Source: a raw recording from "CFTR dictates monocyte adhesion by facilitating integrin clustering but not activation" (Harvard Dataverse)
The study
The authors ask how CFTR, the channel mutated in cystic fibrosis, affects monocyte adhesion and the integrins involved. The flow-chamber recordings cover three experiment days, with or without the chemokine CCL2 and with 0, 10 or 50 µM CFTR inhibitor.

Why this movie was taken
It is one of many fields recorded to compare monocyte behaviour under flow between treatments. This field has no CFTR inhibitor and no CCL2 (the latter inferred from folder and sheet labels). Monocyte source is not recorded for this assay; other folders use human blood monocytes. The paper describes a chamber coated with P-selectin and ICAM-1. Single transmitted-light view with DIC-like relief, no fluorescence; integrins are not labelled. Dark bands at top or bottom appear to be channel walls. Flow is right to left (inferred). About 0.97 µm per pixel (inferred), 512 x 512 px; 200 frames, 0.3 s apart, 0 to 59.7 s, every third raw frame, no registration or shading correction. Shear stress and time since perfusion began are unknown; cell density differs between fields. 'Rolling' names the assay, not each cell's behaviour.

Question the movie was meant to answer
How do untreated monocytes behave on the coated surface under flow over one minute, and does this vary between cells?

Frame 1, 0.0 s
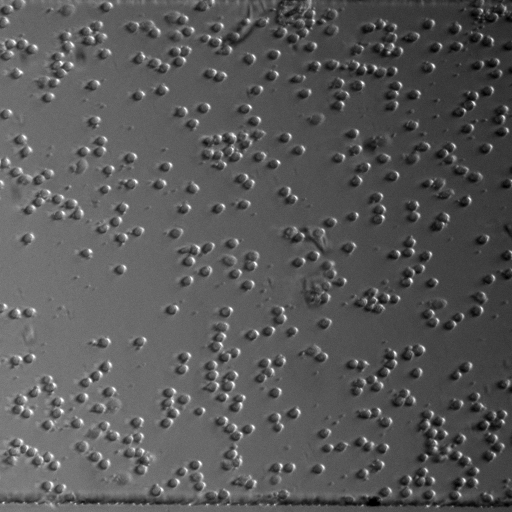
Monocytes leave the bloodstream by grabbing the vessel wall against flow, and this chamber reduces that wall to two ligands. P-selectin catches PSGL-1 on the cell's microvilli through bonds that form and break in fractions of a second, so a captured cell rolls. ICAM-1 binds the β2 integrins LFA-1 and Mac-1, which hold firmly only once they extend and shift to high affinity; in vivo, chemokines such as CCL2 trigger that shift within seconds. Here CCL2 is absent and CFTR is uninhibited, so the field probes the baseline: how many cells roll, stop or let go without added chemokine.

Several hundred cells already sit on the surface, so accumulation began before this frame. Most are compact and round, about 10–12 µm across, as expected of monocytes that have not spread; a few are flatter, elongated or granular and may be spreading, damaged or of another type. Many touch in short chains and clusters, which could reflect bound cells capturing others from the stream, as leukocytes do elsewhere, or clumping before they entered. One still frame cannot separate rolling from arrested cells, or show which integrins are engaged; displacement over the coming seconds will distinguish moving from held cells.

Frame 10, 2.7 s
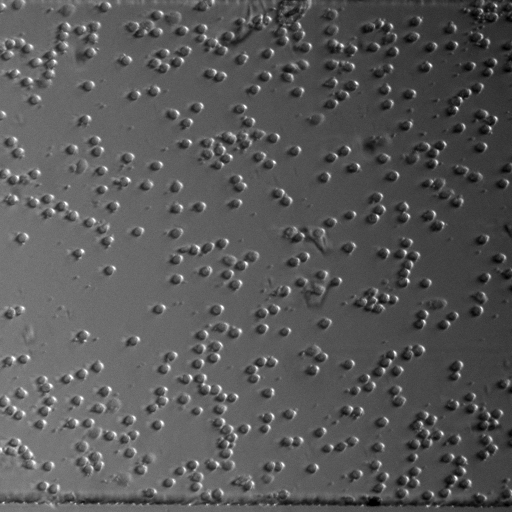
Most monocytes are rolling downstream (leftward) at low speed, while a minority stay put. Isolated round cells moved roughly 5–13 µm in 2.7 s, about 2–5 µm/s, far slower than free cells in the stream should travel. Neighbouring cells and surface debris hold their positions, so this is not stage drift. Such slow travel fits PSGL-1 bonds to P-selectin breaking at the rear as new ones form ahead; speeds vary between cells, probably with bond number and PSGL-1 density.

The held cells include round ones, an elongated one and a compact cluster. They may have β2 integrins bound to ICAM-1 without added chemokine, but 2.7 s cannot exclude a pause.

Chains bend and break as members advance unequally, so many are loose contacts rather than rigid clumps. Near 2.4 s a fast cell streaks in and by 2.7 s sits beside a held, flatter cell, consistent with capture from flow, perhaps cell-assisted.

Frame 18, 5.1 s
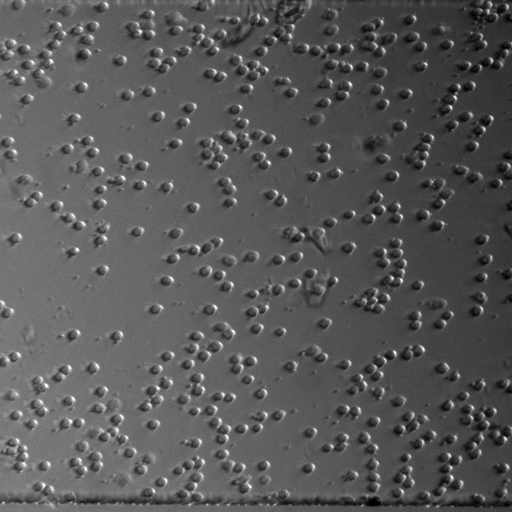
Rolling continues, and the monocytes now show that it is jerky as well as slow. Many isolated cells again advance about 4–10 µm in 2.4 s, but a few travel 15–20 µm, widening the earlier range to roughly 7–8 µm/s on average. One such cell, in the sparse downstream region, makes much of its advance between about 3.0 and 3.9 s and blurs at 3.6 s, then slows. This fits a lapse in which its last P-selectin bonds fail, flow pushes it forward, and new bonds catch it, though bond number cannot be seen.

A minority, including single round cells, a touching pair and most of a compact cluster, stay in place beside rollers. Being round therefore does not decide whether a cell rolls. Low basal β2-integrin binding to ICAM-1 is plausible, but dense P-selectin bonds or a long pause remain possible.

Groups keep reshaping: in one loose foursome, two trailing cells close on their leader, so neighbours in similar flow still advance unequally.

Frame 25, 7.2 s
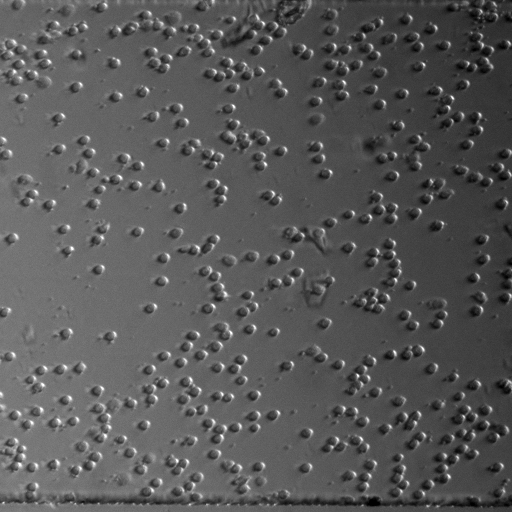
Contact with the surface is reversible for these monocytes: one rolling cell lets go and is caught again nearby. It sits beside small debris at mid-field until 6.3 s, and by 6.6 s has reached the tail of a short chain more than 40 µm downstream. That implies at least 140 µm/s, over fifty times rolling speed, so its P-selectin tethers probably all failed and flow carried it until new bonds, or contact with the chain, stopped it. By 7.2 s another cell occupies the vacated site. A slipping cell crosses the larger debris just upstream from 6.3 to 6.9 s, so this replacement probably slid in along the surface rather than arriving from the stream.

Other rollers keep their pace, many covering 5–13 µm in 2.1 s. Two cells appear to peel off the downstream edge of a loose group whose other members move less, again suggesting weak cell–cell contact.

Several isolated round cells, and most of the compact cluster, do not move at all over this interval. This makes firm holding without added CCL2 more plausible, but the ligand responsible remains unseen.

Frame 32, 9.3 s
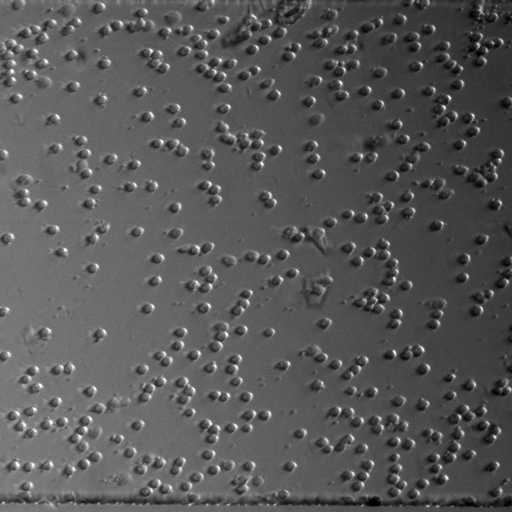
Clusters here are temporary: the monocytes within them can be pulled free, recaptured and lost again one by one. In the loose group downstream of the long held chain, two cells break from the front edge between 7.5 and 7.8 s, jump about 10 µm, then slow and move on as a touching pair. By 9.0 s one of the pair is gone and a streak runs downstream, while its partner nearly stops. Flow probably tore the last P-selectin bonds of one cell while the other kept enough, so bonding differs even between cells under almost the same shear. Where the released cell landed is unclear.

Elsewhere rolling persists, mostly 4–10 µm in 2.1 s, and one cell in the sparse downstream region covers about 20 µm. Faster followers also catch slower leaders, turning side-by-side neighbours into new pairs.

The compact cluster and several lone round cells again hold still. Their hold therefore does not depend on belonging to a cluster, though P-selectin and ICAM-1 contributions still cannot be separated.

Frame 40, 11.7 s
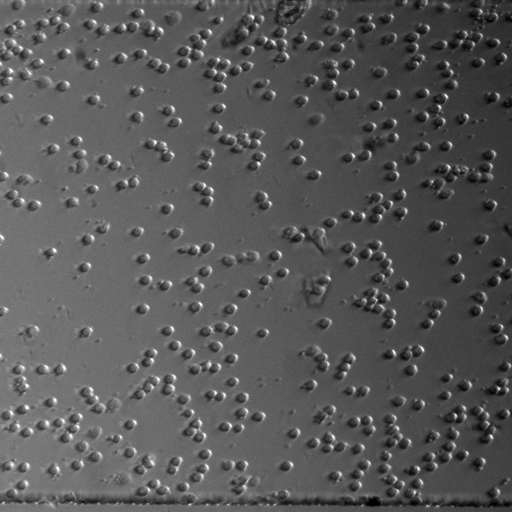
Flat monocytes hold while round ones mostly roll. At least five broad, low-relief cells, including the one beside the short chain near the lower wall, keep their positions throughout these 2.4 s. Spreading could give them more ligand contact and less drag, possibly with integrin–ICAM-1 engagement, though damaged, sticky cells could look similar. Flatness thus goes with holding, but roundness does not predict rolling, since several round cells and the compact cluster also stay put.

Round cells still switch abruptly between slipping and rolling. One bearing small attached debris leaves a touching group between 9.3 and 9.6 s, jumps about 20 µm, then creeps only about 5 µm by 11.7 s. Its tethers probably failed and re-formed on the open surface, so a neighbour was not needed to stop it.

Neighbours can stop a slip elsewhere: a round cell already rolling on the surface beside that flat cell blurs at 9.3 s, slips about 20 µm past it and by 9.6 s lies between the chain's two cells, where it stays. This is a transfer along the surface, not a new capture from the stream.

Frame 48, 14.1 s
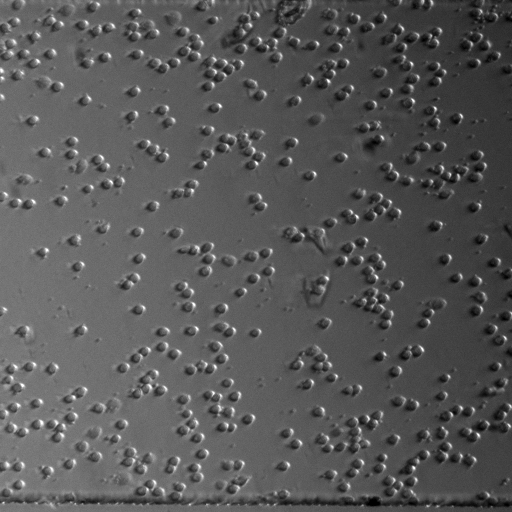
Monocytes already holding the surface can stop moving neighbours. Upstream of a small held group containing a granular cell, a touching trio comes apart: its two upper members slip roughly 15–20 µm between 12.0 and 12.6 s, then slow abruptly against the held cells, while the third creeps after them. Their P-selectin tethers probably lapsed together, and physical blocking, cell–cell binding or fresh surface bonds could each have stopped them. By 13.2 s one monocyte sits downstream of the group and then rolls on. It may have been dislodged by the arrivals, but which cell it was is unclear.

Contact does not guarantee retention. Just below, the debris-bearing member of a pair disappears between 13.2 and 13.8 s while its partner stays bound. Near the downstream edge, a round cell also rolls about 7 µm off a flat one, so what looked like one granular cell was two.

The flat cells, and several lone round ones, still hold without CCL2, while most other round cells keep rolling about 4–14 µm.

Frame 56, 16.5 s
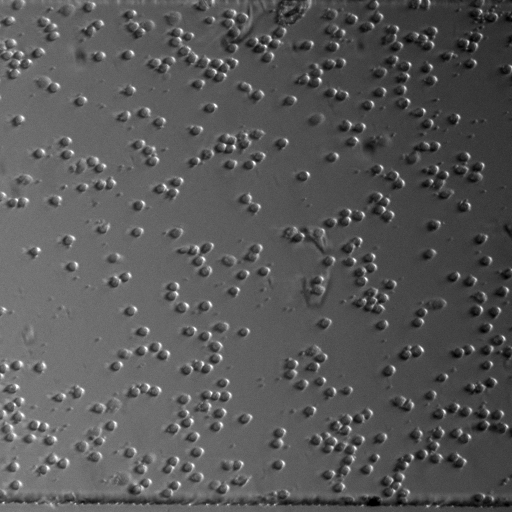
Slow rolling does not protect these monocytes from loss: two lone rollers vanish from places where their neighbours stay bound. One, just downstream of a touching pair, is present at 14.4 s and gone by 15.0 s; another, in the sparse downstream region, rolls until 15.6 s and is gone by 16.2 s. Slow rolling just before loss suggests the last P-selectin tethers failed abruptly. Both probably re-entered the stream, though recapture downstream cannot be excluded. Conversely, a touching pair appears at an empty upstream site between 15.6 and 16.2 s, caught from flow or slipped from further upstream. Such arrivals do not fully replace losses, since the field already holds about 8% fewer cells than at the start.

The granular cell's group only delayed its arrivals. One member slips about 12 µm by 14.7 s, reaching the back of the group's leading cell, then works around to its side by 15.6 s, while the granular cell and an adjacent one hold. This favours temporary blocking or weak contact over firm cell–cell binding.

Most other round cells roll 3–13 µm; flat cells and several lone round ones still hold without added CCL2.

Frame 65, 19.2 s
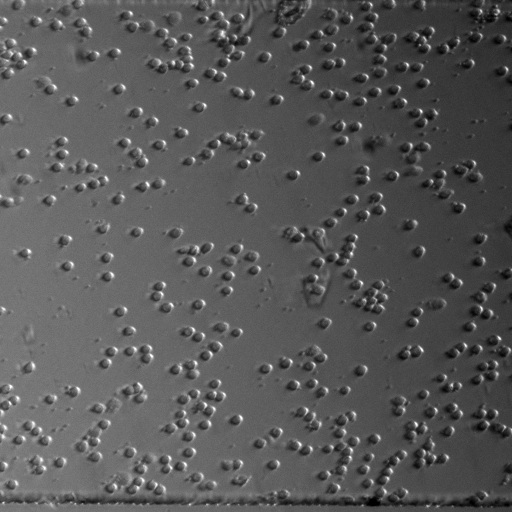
Flat monocytes keep hold while round neighbours work their way past them, which suggests the two differ in their bonds to the surface. In one touching pair in the lower upstream region, the flat cell stays put while its round partner slides gradually around its edge, from the upstream side to alongside it. Cell–cell adhesion or local P-selectin bonds could guide this path; either way, contact has not fixed the partner.

Round cells remain split. Two lone ones lie at nearly the same level across the flow: one does not move, while the other rolls about 12 µm. Another creeps at a few µm/s, then advances about 12 µm between 18.6 and 19.2 s, again fitting a lapse in its tethers. At the compact cluster, a roller closes about 10 µm and settles at the upstream corner, so held cells still act as barriers.

Elsewhere, a sparse downstream pair is reduced to one cell. A new faint oval beside another flat cell is probably a blurred slipping cell, not new spreading.

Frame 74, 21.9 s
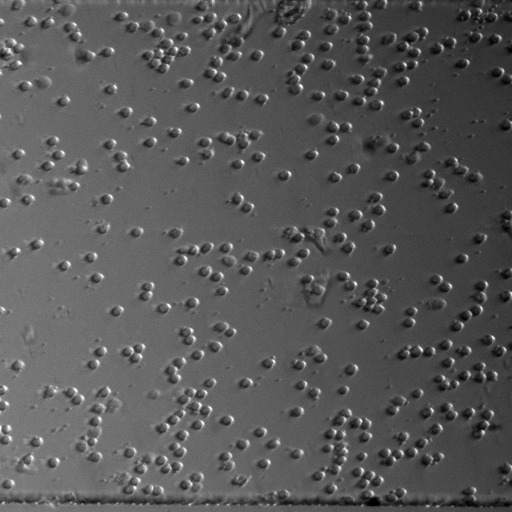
Monocytes lose their hold in pairs as well as singly, and held neighbours often mark where they stop. In the lower upstream region, two of three touching cells leave between about 19.8 and 20.4 s, travel roughly 50 µm at tens of µm/s, and by 21.0 s lie against a column of slower cells; they barely move afterwards. The third stays behind. Flow probably carried the pair once their P-selectin tethers failed, although renewed tethering and physical blocking could both have stopped them.

Nearby, one member of another pair creeps until 20.4 s, slips about 19 µm in 1.2 s, then halts behind two held cells as its partner advances only about 5 µm. Chains can therefore grow by queuing on the surface, without direct capture from the stream.

Isolated rollers mostly cover 5–12 µm, while flat cells, several lone round cells and most of the compact cluster still hold without CCL2.

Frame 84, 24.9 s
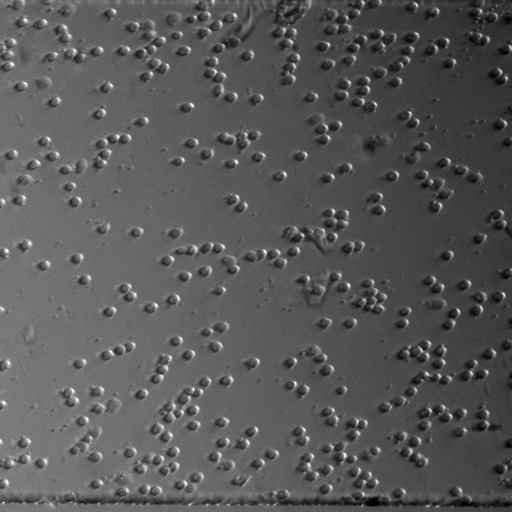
Round monocytes can work past flat ones and detach from them while the flat cell stays anchored, so cell–cell contact is weaker than the flat cell's hold on the surface. At mid-field, a round cell creeps about 6 µm along a flat partner until 24.3 s, then jumps roughly 15 µm to its downstream side by 24.9 s. Flow probably builds load on its remaining tethers until they fail. Near the downstream edge, another round cell apparently leaves a flat one similarly.

Slipping cells are also caught on open surface. A cell missing from a touching column at 21.9 s probably accounts for a blurred cell about 27 µm downstream in the same frame; this cell is sharp by 22.5 s, then advances only about 4 µm, without touching a neighbour. New P-selectin bonds are the likely brake, so this looks like renewed tethering after a slip rather than capture from the stream.

In the crowded upstream region, two neighbours slip roughly 20 µm, mostly by 23.4 s, then slow. Flat cells, some lone round ones and most of the compact cluster still hold.

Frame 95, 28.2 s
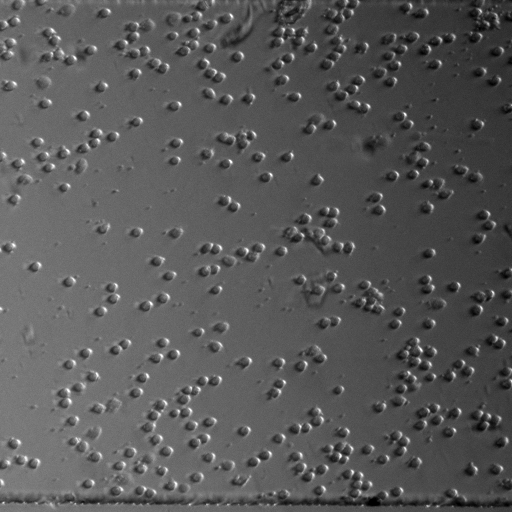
Held monocytes continue to act as collection points, gathering rolling or slipping cells that would otherwise travel on. In the lower upstream region, a held cell on dark debris, with a cell creeping at only 1–2 µm/s beside it, gains two round cells between 27.0 and 27.6 s. They stop on the upstream side and are still there at 28.2 s; they probably slipped in from beyond the field, and blocking or new P-selectin bonds could each have halted them. A gentler route appears downstream of the compact cluster, where a roller closes about 14 µm on a stationary round cell, slowing as they meet.

Loss continues too. One of two round cells working past a flat cell is gone between 26.4 and 27.0 s, while its partner rolls on and the flat cell stays anchored. The long chain also sheds its two most downstream cells, so holding a position for many seconds does not guarantee lasting arrest.

The other flat cells and several lone round ones hold without CCL2. Part of the compact cluster blurs at 28.2 s, possibly a member slipping or a cell arriving.

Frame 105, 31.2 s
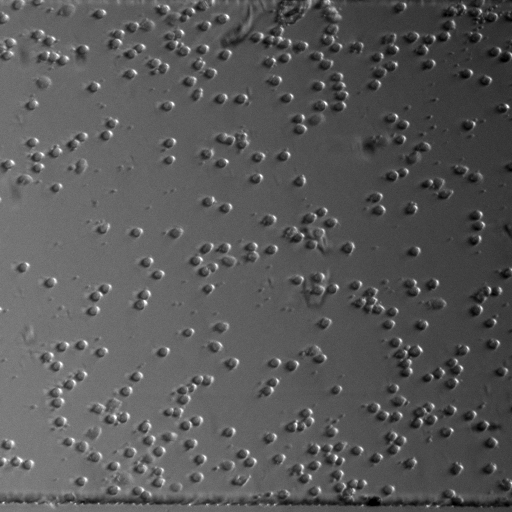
Monocytes gathered by held neighbours often stay only briefly, so these collection points probably delay cells more than they recruit them. Of the four cells on the dark debris in the lower upstream region, the two recent arrivals leave between 28.5 and 28.8 s, slip about 30 µm and pause among another group. By 30.0 s they have gone from there, and two cells sit about 60 µm further on, probably the same pair. The original two keep their places: one does not move and the other creeps at 1–2 µm/s, so blocking held the arrivals for barely a second while the older contacts survived.

A tight foursome just upstream of a flat cell then drops to one between 29.7 and 30.0 s, while the flat cell does not move. Over the same interval, a nearby pair loses its upstream member as its partner stays. P-selectin tethers probably failed cell by cell, or a collision dislodged some; where these cells went is unclear.

At the compact cluster, an upstream member slides across its neighbours from 28.2 s, emerges on the downstream side by 29.1 s and is swept off about 0.6 s later. The rest of the cluster, the other flat cells and several lone round ones still hold without CCL2, and other round cells mostly advance 5–16 µm.

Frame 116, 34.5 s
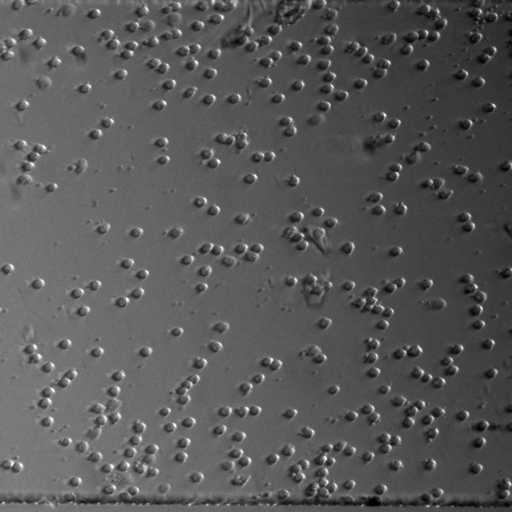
Monocytes in contact can lose their hold together, yet the surface catches them again without help from a held neighbour. In the lower mid-field, a tight foursome blurs at 32.4 s; three members slip tens of µm, then slow on open surface, ending about 50 µm downstream as a row, while the fourth rolls only about 15 µm. A failing P-selectin tether may have shifted load onto touching cells, or a passing cell may have struck the group; neither cause is visible. The open-surface stop favours new bonds over physical blocking here.

Upstream, three cells move off a held pair. Two of them slip 26–29 µm in steps between 31.8 and 33.6 s while the third rolls about 11 µm; all then creep as a column and the pair stays. A nearby lone roller blurs at 33.3 s and is gone by 33.9 s, probably released into the stream.

Other rollers advance about 5–19 µm. The flat cells, several lone round ones and most of the compact cluster do not move, so the split between holding and rolling persists without CCL2.

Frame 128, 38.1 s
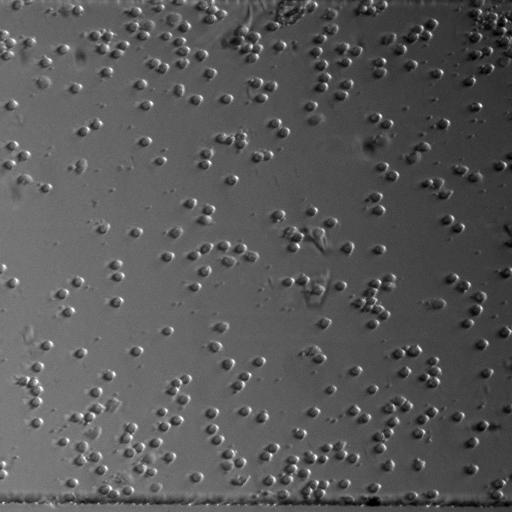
The monocytes lose their hold cell by cell, even among touching neighbours under nearly the same shear. In a row of three at lower mid-field, the middle cell leaves between 36.3 and 36.9 s while the other two roll on. In the sparse downstream region, a cell rolling against a partner is gone between 37.5 and 38.1 s, although the partner stays bound. Abrupt failure of the last P-selectin tethers after steady rolling would explain both, though recapture further along cannot be excluded.

A held flat cell in the lower upstream region resists contact: a round roller works around it from the upstream to the downstream side, about 21 µm in 3.6 s, without displacing it. The flat cell's grip therefore exceeds the push of a rolling neighbour, but the ligand remains unseen.

Near the downstream edge, a pair separates; its members slip to the same column of slower cells about 2 s apart, again consistent with queuing. Flat cells and most of the compact cluster still hold without CCL2.

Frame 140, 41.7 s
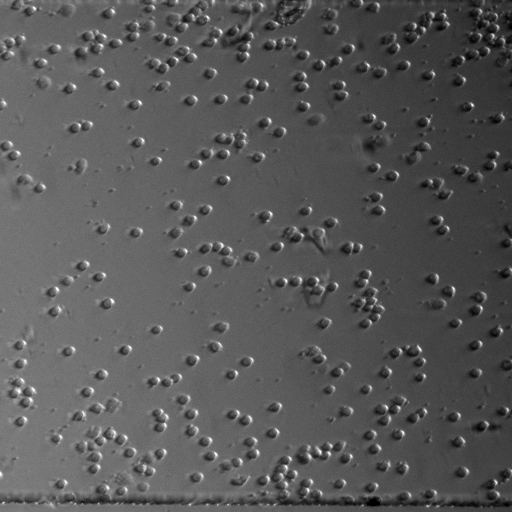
A passing monocyte can apparently dislodge a slow one, and catching it again needs no held neighbour. At lower mid-field, a lone roller barely moves until a second cell arrives against its upstream side by 39.3 s. By 39.9 s only a faint streak lies downstream, and at 40.5 s two cells sit on open surface, roughly 40 µm from where they touched. By 41.1 s one is gone while the other creeps. Added drag or the collision probably broke the roller's P-selectin tethers, though chance failure is possible. In a touching pair nearby, one cell is also lost between 40.5 and 41.1 s as its partner rolls on.

Within the compact cluster, outer members roll downstream along its edges while several core cells stay fixed, so firm holding belongs to individual cells rather than the group. On the mid-field debris, an arriving cell slides around a held one without displacing it.

Flat cells and several lone round ones still hold without CCL2; many others roll 5–12 µm.

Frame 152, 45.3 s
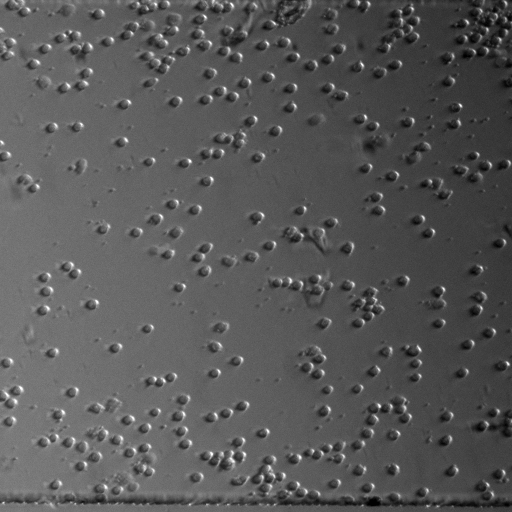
Held monocytes continue to slow those arriving without keeping them for long, so cells pass along the surface in relays. At the mid-field debris, the upper cell of the held group creeps off downstream and joins a two-cell row by 43.5 s. Another cell rolls off the compact cluster's edge, slips about 24 µm between 44.7 and 45.3 s, and takes its place. By the granular flat cell, a round cell slips about 20 µm by 42.3 s and stops beside the held partner; a follower then creeps up behind.

Blocking is not the only brake: a debris-bearing cell blurs at 42.9 s, moves about 20 µm and then scarcely advances on open surface, fitting renewed P-selectin bonds.

Near the lower wall, a blurred clump slips in steps of about 20 µm and merges with another group by 45.3 s. Its members probably shared load, perhaps partly above bound cells, but cannot be followed individually.

Flat cells, several round ones and the cluster's core still hold without CCL2; most other cells roll about 5–16 µm.

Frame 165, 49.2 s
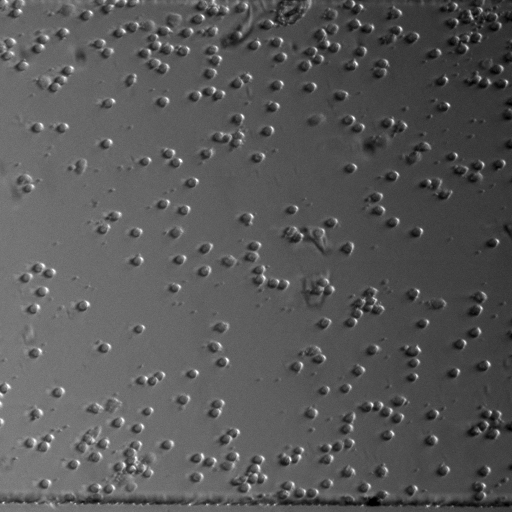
Monocytes that travel as a clump outpace single rollers, so loosely shared contacts do not make adhesion firmer. The blurred clump near the lower wall only paused against the group it reached at 45.3 s. From about 46.5 s it moves on at tens of µm/s and joins a granular group roughly 90 µm downstream by 49.2 s, leaving several cells behind. Its members may ride partly above the surface, with greater drag and few P-selectin bonds of their own, though this cannot be seen.

At the mid-field debris, the upper cell slips about 24 µm by 46.5 s and stops against the three-cell row, which itself creeps on to reach a held cell downstream. A roller from upstream closes on the debris group, continuing the relay.

Neighbours still part: a nearby trio loses its leading cell by 46.5 s, and the granular cell's group loses one round member between 47.4 and 48.0 s.

Isolated rollers mostly advance 9–15 µm, while flat cells, several lone round ones and the compact cluster's core hold without CCL2.

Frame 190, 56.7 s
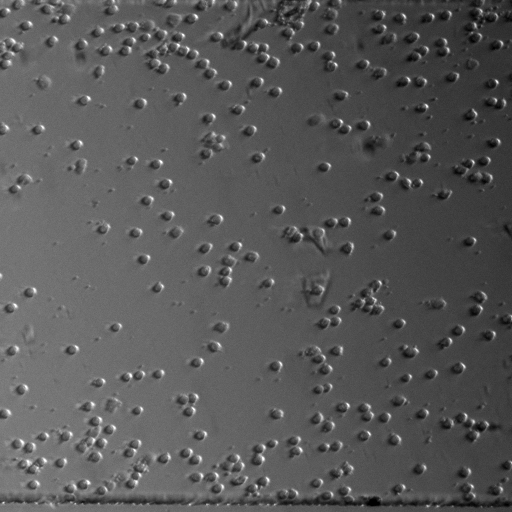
Monocyte rolling has not slowed: lone cells mostly cover 13–35 µm in these 7.5 s, about 2–5 µm/s, as in the first seconds. The number of stationary cells has not grown either, so rollers are not gradually converting to arrest. This fits P-selectin tethering without a chemokine signal. P-selectin binding alone can activate β2 integrins on neutrophils over sub-seconds to minutes (PMC9692129), so some arrest could still arise by that route.

Held cells still gather these rollers. Two cells creep about 15–20 µm off the compact cluster's downstream edge and stop against a lone held cell, while another roller reaches the cluster's upstream side. Two more roll steadily up to the granular cell's group.

Release continues alongside. At the mid-field debris, two cells leave between 49.2 and 50.4 s while their neighbour stays. The row downstream splits: its two leaders slip, then slow against a held cell, while one follower blurs at 52.8 s and is gone by 54.3 s. Above mid-field, a four-cell group that had crept only a few µm here shifts downstream together by 56.7 s, so very slow creeping is not lasting arrest. Most flat cells, several lone round ones and most of the cluster's core still hold.

